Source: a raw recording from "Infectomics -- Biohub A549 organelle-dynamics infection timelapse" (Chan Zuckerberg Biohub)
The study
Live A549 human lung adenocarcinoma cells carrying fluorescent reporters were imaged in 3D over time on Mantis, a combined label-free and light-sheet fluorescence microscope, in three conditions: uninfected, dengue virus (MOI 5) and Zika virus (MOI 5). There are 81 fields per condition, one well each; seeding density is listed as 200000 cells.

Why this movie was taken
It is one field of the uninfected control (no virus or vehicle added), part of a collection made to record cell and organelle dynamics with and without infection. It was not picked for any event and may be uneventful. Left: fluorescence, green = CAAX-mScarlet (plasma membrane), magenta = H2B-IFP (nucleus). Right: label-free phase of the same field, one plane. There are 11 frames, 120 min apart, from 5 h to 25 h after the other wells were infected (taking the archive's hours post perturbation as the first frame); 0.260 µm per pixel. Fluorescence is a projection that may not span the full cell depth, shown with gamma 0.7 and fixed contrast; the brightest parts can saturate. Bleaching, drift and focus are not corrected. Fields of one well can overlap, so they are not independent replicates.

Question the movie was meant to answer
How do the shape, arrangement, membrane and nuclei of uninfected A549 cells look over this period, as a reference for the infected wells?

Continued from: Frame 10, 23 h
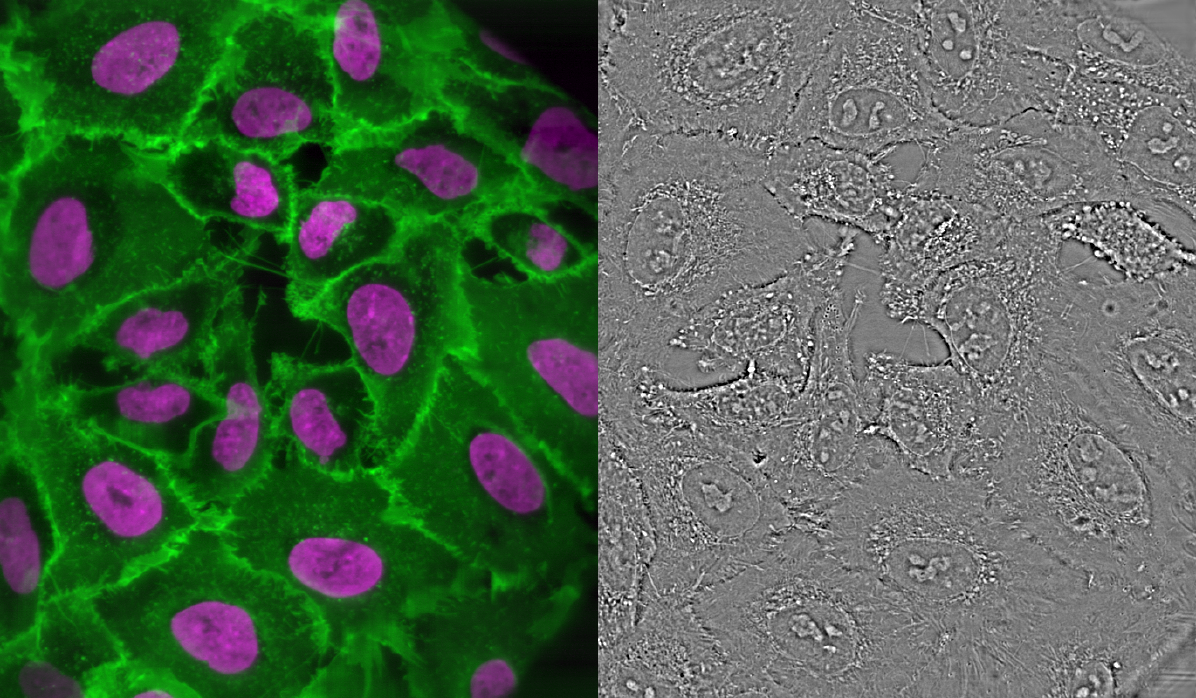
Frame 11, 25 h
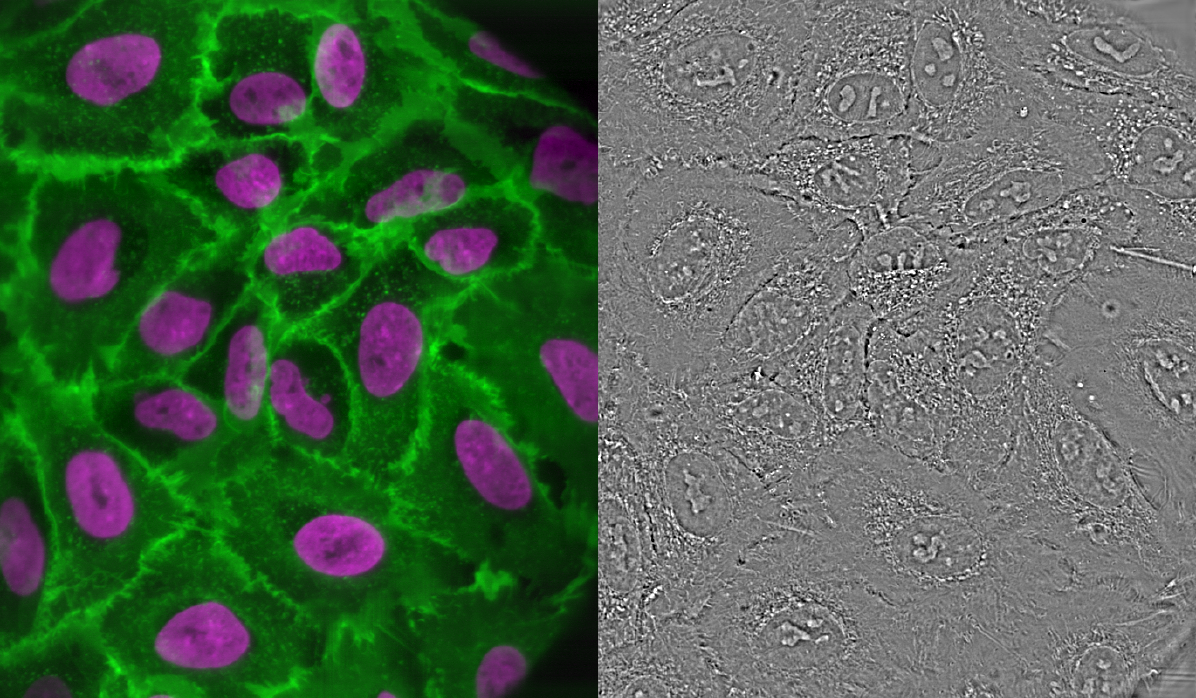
The sheet has nearly closed again, mainly because the presumed daughters flattened and spread over the substrate their parents had vacated. The threads and open ground seen at 23 h have given way to shared, membrane-rich borders. In phase these cells are less compact, and the nuclei of the upper and left pairs have grown about 25–37% in projected area, which fits post-mitotic re-spreading and early G1 nuclear growth and supports the earlier reading of division. In other epithelial cultures, daughters re-spread along retraction fibres into their mother's footprint (PMC7614879).

Spreading came with movement into the gap: the lower pair's left nucleus shifted about 15 µm and the upper pair's right nucleus about 9 µm. The compact right-edge cell also flattened and lost its beaded margin while its nucleus nearly doubled in area and moved about 22 µm inward; the straight fibre behind it may be a retraction fibre or a remnant link to an unseen sister.

The lower daughter that carried an H2B-positive body at 23 h now has a round one beside its curved nucleus, with a fainter second speck, perhaps nuclear blebs or micronuclei from mis-segregated chromosomes. No condensed or fragmented chromatin is visible. This uninfected baseline therefore includes migration, transient gaps and division, with occasional nuclear irregularity.

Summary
A549 cells form a loose epithelial sheet in which crawling, tension between neighbours and division all reshape coverage. At 5 h, two groups faced each other across bare substrate. By 7 h an isolated blebbed cell had probably joined the lower group, its nucleus moving about 66 µm. From 9 to 11 h, ruffled lamellae and flanking cells ringed the gap, with smooth concave edges suggesting shared contractile tension. Cells then slid past one another: one probably left the upper group by 15 h, trailing retraction fibres, repolarised by 17 h and bridged the gap by 19 h.

A rounded pair at 9 h, probably finishing division, and rounded mitotic cells at 13 and 17 h were replaced by spread interphase cells two hours later. The sheet nearly closed at 21 h, but three neighbouring cells, and probably a fourth, divided by 23 h, reopening ground until the presumed daughters spread by 25 h. Coverage therefore rose through migration and spreading, while division added cells and temporarily opened holes.

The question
The movie answers this partly. Uninfected cells begin with spread or elongated shapes, spiky free edges and ruffles (5–11 h), and end as a near-continuous sheet with CAAX-rich borders (21 and 25 h). Most nuclei are oval with nucleoli visible in phase; some are indented or lobed throughout, so these features alone should not be read as viral effects. Rounding linked to division appears at 9, 13 and 17 h, transient bead-like blebbing occurs without nuclear fragmentation, and no clear death is seen. H2B brightness falls across the field from 5 to 9 h, so it is not a stable baseline. Crowding changes greatly, so infected wells need matching for time and local density. Two-hour sampling misses most of cytokinesis, a projection cannot establish full 3D shape, and one field cannot represent the well or show a difference from infection.

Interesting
First, three adjacent cells, and probably a fourth, divided between 21 and 23 h, just after near-closure. Shared cell-cycle timing, mechanical stimulation or chance could explain this. The divisions are fairly likely, their coordination uncertain. A FUCCI reporter, 5-min imaging and spatial statistics across fields would test it.

Second, the isolated cell's H2B saturated the display at 5 h. The nucleus matched to it, also by nucleolar shape, was at least 2.7 times the field median at 9 h (gamma removed), still 1.8 times at 15 h and 1.3 times at 25 h. A persistent excess allows high reporter level, while the decline suggests flattening, bleaching or dilution as well. Its projected area grew only about a quarter from 9 to 25 h, so flattening alone is a doubtful explanation. Confidence in the match is moderate. Frequent 3D imaging with unsaturated H2B could compare nuclear volume, height and integrated signal, and show whether blebs drive the crossing.

Third, one presumed daughter carries a small H2B-positive body at 23 and 25 h, possibly a micronucleus or nuclear bleb. The body is clear, its identity is not. Lamin, cGAS and centromere staining, plus faster imaging through mitosis, would help. Its baseline frequency matters because micronuclei have been reported to activate cGAS–STING in other cancer cells (PMC7210884), although newer reporter work finds cGAS activation by genotoxic stress rare and uncoupled from micronuclei (PMC13561860).

